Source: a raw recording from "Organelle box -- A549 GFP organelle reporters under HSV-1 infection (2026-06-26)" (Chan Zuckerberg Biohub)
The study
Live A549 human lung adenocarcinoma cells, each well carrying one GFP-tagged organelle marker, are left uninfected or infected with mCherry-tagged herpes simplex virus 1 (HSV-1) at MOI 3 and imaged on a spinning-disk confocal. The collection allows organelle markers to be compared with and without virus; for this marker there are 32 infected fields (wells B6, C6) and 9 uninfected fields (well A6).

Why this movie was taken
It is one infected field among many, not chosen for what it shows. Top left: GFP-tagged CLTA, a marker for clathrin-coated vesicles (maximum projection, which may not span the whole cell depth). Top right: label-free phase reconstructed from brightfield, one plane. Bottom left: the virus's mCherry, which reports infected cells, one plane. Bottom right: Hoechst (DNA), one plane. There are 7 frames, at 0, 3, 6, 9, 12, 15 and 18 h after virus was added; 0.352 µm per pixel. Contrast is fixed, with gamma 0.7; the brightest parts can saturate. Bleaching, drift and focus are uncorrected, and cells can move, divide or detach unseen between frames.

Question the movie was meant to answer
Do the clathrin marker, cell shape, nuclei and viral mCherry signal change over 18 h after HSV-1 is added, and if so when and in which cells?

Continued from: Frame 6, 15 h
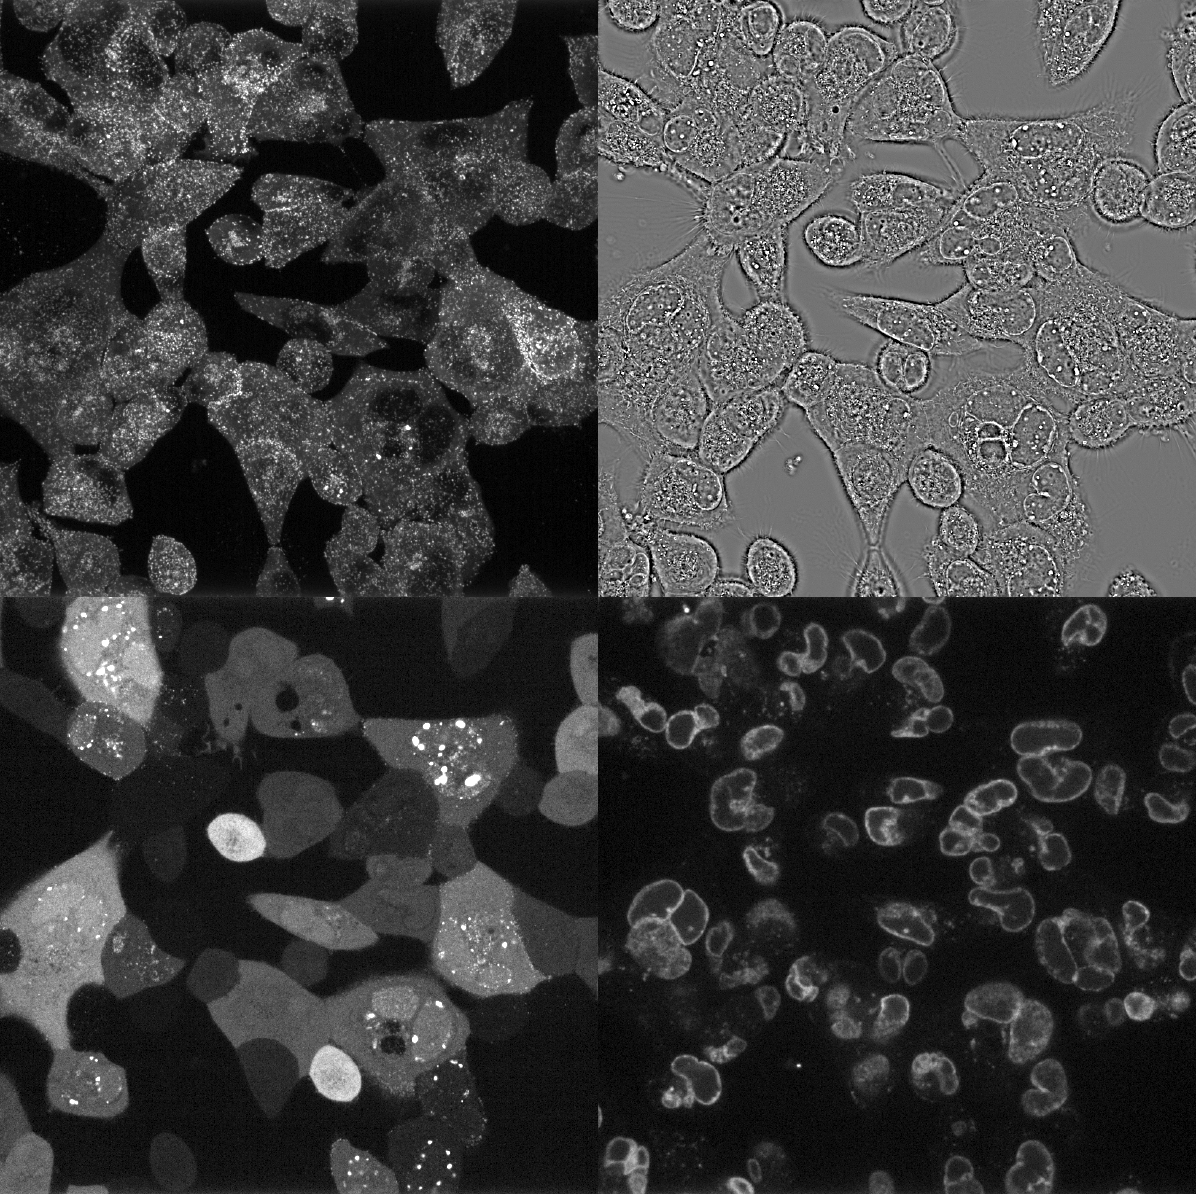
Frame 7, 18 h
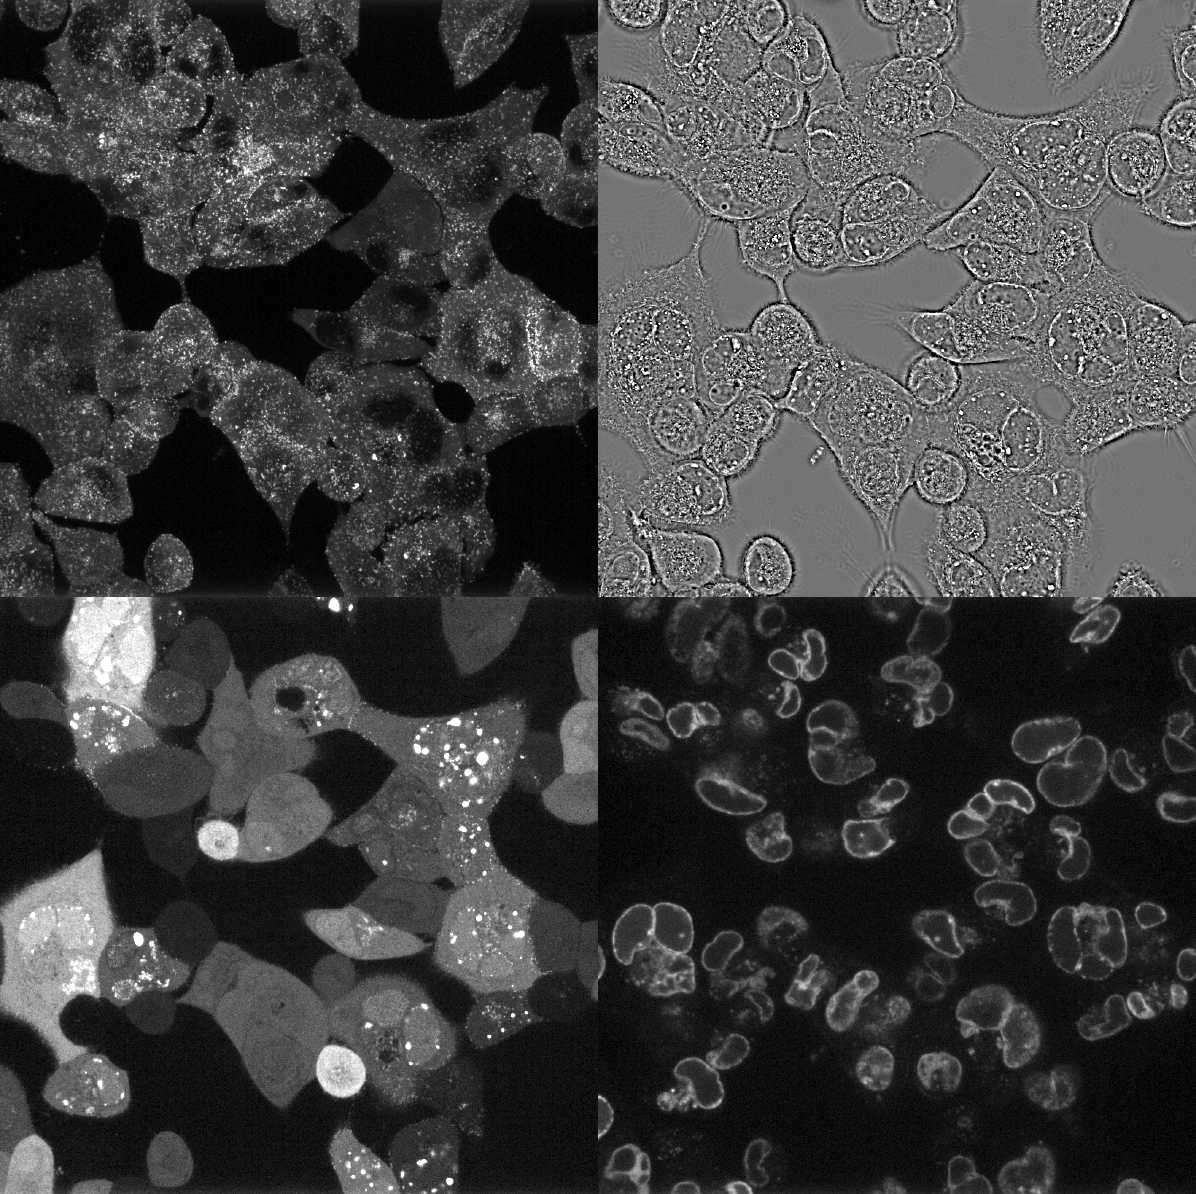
Infection is now in a late phase in which viral protein collects into discrete bodies as well as accumulating, and most of the brightest bodies are nuclear. In the bright binucleate cell at the left, mCherry puncta line the inside of the chromatin rims, and a granular patch has appeared over a third, lobed Hoechst-positive body beside those nuclei. The polygonal cell's large bodies remain within its nuclei, which have swollen to about 240 and 360 µm² from about 100 and 190 µm² at 9 h. These may be sites of capsid assembly or protein aggregates. The left cell's neighbour and the cell below the upper-left one also carry bodies outside their nuclei, which could be envelopment sites, aggregates or degradative compartments. mCherry also lines the contact between the saturating upper-left cell and the cell below, consistent with viral products sent to junctions for cell-to-cell spread.

Two touching cells in the lower middle, about threefold apart in mCherry at 15 h, are now nearly equal. The polygonal cell and the small cell below it have likewise lost their mCherry step. Fusion could explain both, but so could the dimmer cells catching up.

Hoechst rims persist, and even the bright round cells remain attached, so widespread lysis has not begun. Some upper gaps close as cells respread, though total gap area holds near 30%.

CLTA still varies: one angular infected cell is mostly diffuse with few puncta, while many others keep puncta and perinuclear clusters. Uninfected cells at 18 h mostly keep a compact cluster beside a sharp nuclear void, so infection probably loosens this arrangement, but rounding in the projection could contribute.

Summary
HSV-1 uses the A549 nucleus to express and copy its genome and build capsids, which then need cytoplasmic membranes for their final envelope; clathrin serves nearby surface, endosomal and trans-Golgi traffic. At 0 and 3 h, no mCherry was detectable in a sheet already containing many lobed or multi-part nuclei. By 6 h, one large cell and perhaps its neighbour expressed viral protein, while many mCherry-negative cells were already retracting and some had Hoechst-rimmed nuclei. At 9–12 h expression spread asynchronously and rims became common, probably as replication compartments displaced host chromatin. By 15 h most cells carried some mCherry. At 12–18 h bright mCherry bodies formed mainly inside swelling nuclei, perhaps as assembly sites or aggregates; a few cells also had cytoplasmic bodies. Some rounded cells respread and some gaps closed, and widespread lysis was not seen. CLTA puncta persisted throughout, while perinuclear clusters varied between cells and over time.

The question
Largely answered for virus and nuclei, partly for shape and clathrin. Viral mCherry is absent at 0–3 h, in one or two cells at 6 h, in about a fifth of nuclei at 9 h, half at 12 h and most by 15 h. Hoechst rims rise from 2–5% of nuclei at 0–3 h to 20% at 6 h, 37% at 9 h and about 60% at 15–18 h, against at most 9% in two uninfected fields; they often precede detectable mCherry. This agrees with chromatin marginalization and later nuclear enlargement in other HSV-1-infected cells (PMC6832731). Gaps grow from under 1% of the field to about 30%; two other infected fields do the same while the uninfected fields close theirs and keep dividing, so shape change probably follows infection even in cells without mCherry. The uninfected fields come from one initially sparser well, which limits this. CLTA's nuclear voids fill in from 6 h only in infected fields, mainly fitting rounding seen in projection. Uninfected cells mostly keep compact clusters, whereas infected cells lose, keep or regain them; no uniform response follows mCherry. Cell tracking and matched z-stacks are needed to separate clathrin change from shape.

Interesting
1. Two touching lower-middle cells have a threefold mCherry step at 15 h that almost disappears by 18 h, and the upper-right polygonal cell and the small cell below it lose theirs too. Their cytoplasms may have fused through viral glycoproteins; moderate-to-low confidence, since the dimmer cells could have caught up. Imaging every few minutes with a membrane dye, or mixing differently labelled cells, would test this.

2. In the polygonal cell, fine nuclear mCherry granules at 12 h give way to bodies up to 4–5 µm across at 15–18 h, nearly all within the chromatin rims. Viral product may coalesce at nuclear assembly sites or aggregate. Confidence is high for the nuclear position in this plane, low for its meaning. Z-stacks with capsid and ICP8 markers, then electron microscopy, would identify them.

3. The polygonal cell's two nuclei differed about twofold in mCherry at 12 h but were similar by 15 h. Each nucleus may receive or activate genomes independently. Confidence is moderate for the inequality, low for its cause. Volumetric imaging with viral-DNA FISH and ICP8 staining would separate genome number from timing.

